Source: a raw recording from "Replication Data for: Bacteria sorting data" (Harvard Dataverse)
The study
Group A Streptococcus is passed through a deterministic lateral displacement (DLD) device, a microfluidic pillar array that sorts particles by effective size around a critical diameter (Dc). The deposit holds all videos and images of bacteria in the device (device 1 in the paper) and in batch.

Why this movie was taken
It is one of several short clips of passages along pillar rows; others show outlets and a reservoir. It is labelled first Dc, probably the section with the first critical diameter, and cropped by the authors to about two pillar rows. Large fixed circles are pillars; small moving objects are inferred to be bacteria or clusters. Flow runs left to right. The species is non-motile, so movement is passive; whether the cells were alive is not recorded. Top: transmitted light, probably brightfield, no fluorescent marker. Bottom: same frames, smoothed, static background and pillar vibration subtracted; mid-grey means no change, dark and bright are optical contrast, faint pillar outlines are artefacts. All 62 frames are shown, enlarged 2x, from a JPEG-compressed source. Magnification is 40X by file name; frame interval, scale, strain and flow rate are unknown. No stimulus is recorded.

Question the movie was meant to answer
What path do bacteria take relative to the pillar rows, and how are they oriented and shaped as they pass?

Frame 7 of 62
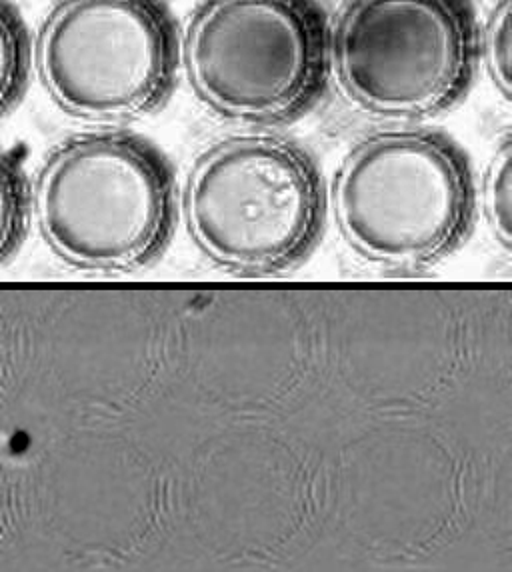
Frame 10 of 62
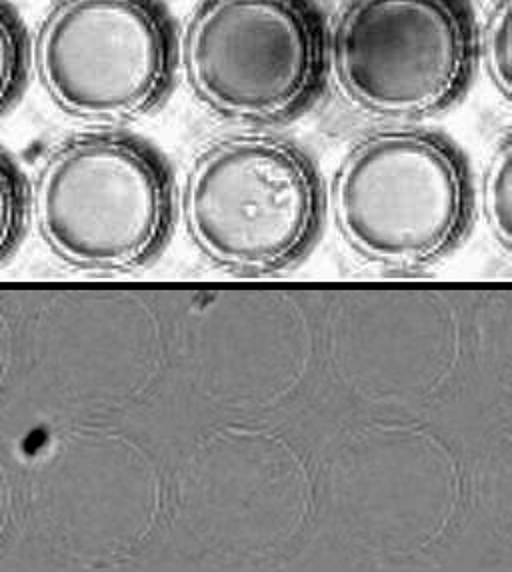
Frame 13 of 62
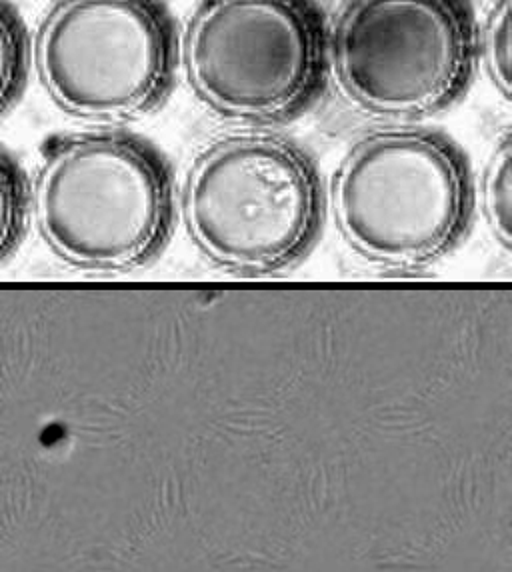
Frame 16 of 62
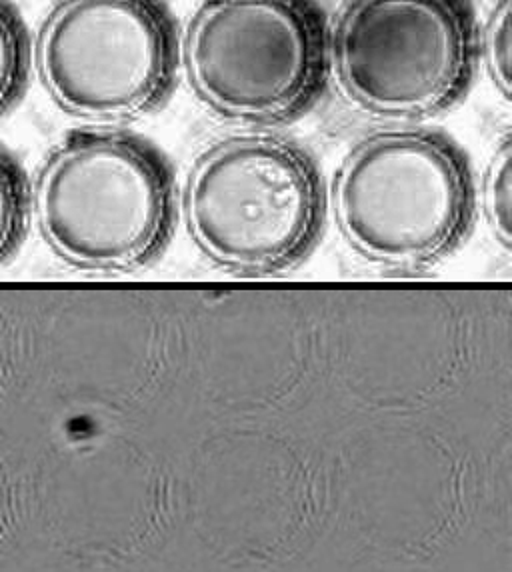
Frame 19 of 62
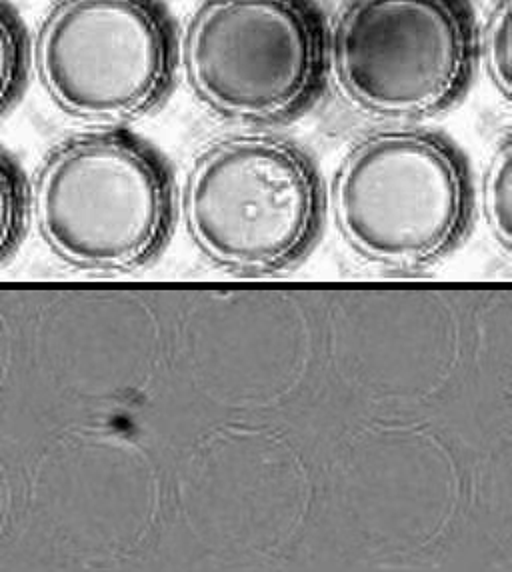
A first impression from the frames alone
One pillar encounter resets the lateral track, and later pillars only maintain it. Seen (by eye): the larger particle crosses the first gap clearly lower than the second, by about a third of its length. It then crosses the second, third and fourth gaps at almost the same height and all three crests at almost the same height. Nearly all the net shift away from the row therefore occurs at the first pillar. It also crosses the second gap about one and a half times as fast as the first. Established: inertialess flow past a fore-aft symmetric pillar returns a sphere to its incoming streamline unless contact, roughness or another non-reversible interaction intervenes. Inference: the first pillar supplied a steric push, or a turn of the elongated body acted like one, and placed it on a limiting track set by its closest approach. This one-step capture is stronger evidence for bumping than merely passing three gaps. The slight rise of the pillar row could explain a small equal shift per pillar, but not one large shift followed by almost none.

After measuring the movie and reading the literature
One big first-pillar jump, probably not fully kept
One clump of bacteria really was shifted away from a row of pillars mostly at the first pillar, but because the row climbs in the picture it probably drifts part of the way back afterwards, and none of four clips shows one pillar setting a lasting new track.

The decisive tests are missing: no streamline model of this array, no clean small tracers, and only four lead particles, all in clips the authors labelled displaced.

In a deterministic lateral displacement array a large enough particle is pushed off the streamline beside a pillar and keeps its lane. The first reader proposed that one pillar did this at once to the larger streptococcal particle and that later pillars only kept it there.

The jump is real in this one particle. It crosses gaps 1-4 at image heights 152.6, 142.5, 142.4 and 142.6, and the raw panel shows the same 10-px step. View edge, vibration and repeated frames do not explain it.

That later pillars only maintained it is doubtful. The row climbs about 2.75 px per pillar, unevenly, so a flat image height means approach to the row. Row-frame heights are 152.6, 145.2, 147.9 and 150.8, a return of about three quarters, or 50-110% with my assumed errors.

Speed gives mixed evidence. Raw gap speeds, 5.2, 8.3, 6.65 and 5.2 px/frame, follow row-frame height across three particles (r=-0.96, against -0.70 in the image frame). But crest speed also falls, from 15.4 to 10.2, and a small follower slows from 5.3 to 4.2, so the flow probably slowed. Normalised by crest speed, the main particle gives 0.37, 0.57, 0.52 and 0.51, which suggests that much of the shift was kept and fits a smaller tilt best. The return therefore rests mainly on pillar positions; I put it at about 65%.

Zero of three other movies show one jump and then nothing. Their largest steps come at pillar 2 or at two pillars in a row, and two later move back. In the same array, row-frame heights of three particles after pillar 1 differ by 14 px, so they do not collapse onto one track after one encounter.

Seen: displacement, a climbing row, and bodies that turn by 240-700 degrees (3 of 3 measured). Untested: the cause. A short-range push on a turning body is likeliest, but contact is hidden by the blurred rim. Flow changes, uneven pillars and depth remain open, and two small followers also rise about 5 px per gap.

The proposed mechanism is in print: irreversible post collisions with a fixed outgoing offset, fitted to spheres, in PMC4985627. The source paper was not found and the record describes no trajectories. A weak lead remains: the three tracks lie within 2.6 px at gap 4, which might be gradual capture. Many particles, with offsets and body angles measured relative to the row, would be needed.

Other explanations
1. One-step capture on a contact-limited track, then maintenance (first reader): about 15%. For: flat image-frame gaps 2-4; normalised speed nearly flat after gap 2. Against: row-frame return; 0 of 3 other movies repeat it; row-frame heights after pillar 1 are 145.2, 159.2 and 150.4 for three particles in one array (spread 14 px), where a one-step collapse predicts one output apart from differences in width.
2. Orientation-dependent shifts, compatible with the best explanation: about 40%. For: 3 of 3 bodies measured turn in one sense, by about 385, 700 and 240 degrees, and shifts differ from pillar to pillar. Against: orientation comes from blurred, compressed 30-px objects and its link with shift size was not tested.
3. Flow or pillar irregularity as a contributor: about 30%. For: uneven row steps; apparent slowing during the main clip; small followers also rise about 5 px per gap in 2 of 2, so image-frame rise does not need a large particle. Against: 3 particles in the same array have different step sequences.
4. First-gap measurement artefact: below 5%; two panels agree.
5. Depth or out-of-plane motion: about 10%, not testable.

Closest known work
Nearest opened: PMC4985627 (passages read). Spheres of 1.59-3.16 mm driven by gravity through posts. Its collision model: an incoming offset at or below a critical value leaves with exactly the critical offset (irreversible), larger ones are reversible; this gives locked or zigzag motion. Same: the mechanism the first reader inferred, including one large shift followed by a fixed outgoing offset. Different: bacteria clusters, flow-driven, turning; outgoing offset not constant here. Left as new: nothing established, only a possible gradual convergence in 3 particles.
PMC7770818 (passages read): DLD review; bump and zigzag modes, anisotropic permeability, chain-length sorting of Streptococcus pneumoniae (Beech et al.), mixed-motion papers in its references. No per-pillar offsets in the passages read.
PMC13118485: word search only, no match; abstract on microsphere clusters.
PMC12113680, PMC6630740, PMC11946269, PMC10043002: openings only, not opened.

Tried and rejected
Free circle fits jumped between pillar rims (radius 53-62 px) and were not used; strip and annulus correlation gave the tilt.
My first reading, that the particle slowed to its starting speed because it sank back to the row, was weakened: crest speeds and a follower suggest that the flow itself slowed.
A fixed pillar defect as sole cause was rejected, since 3 particles in the same array differ.
Contact at crests could not be judged because the blurred rim overlaps the particle.
Followers were linked semi-automatically (about +/-2 px) and their size relative to the critical diameter is unknown, so they are not a clean tracer control.
Could processing make it? Background subtraction: no, the raw panel agrees. Cropping and an uncorrected camera or row tilt: yes, these make the apparent flatness after gap 2. Two-dimensional projection hides depth. The clips are author-selected, short excerpts.

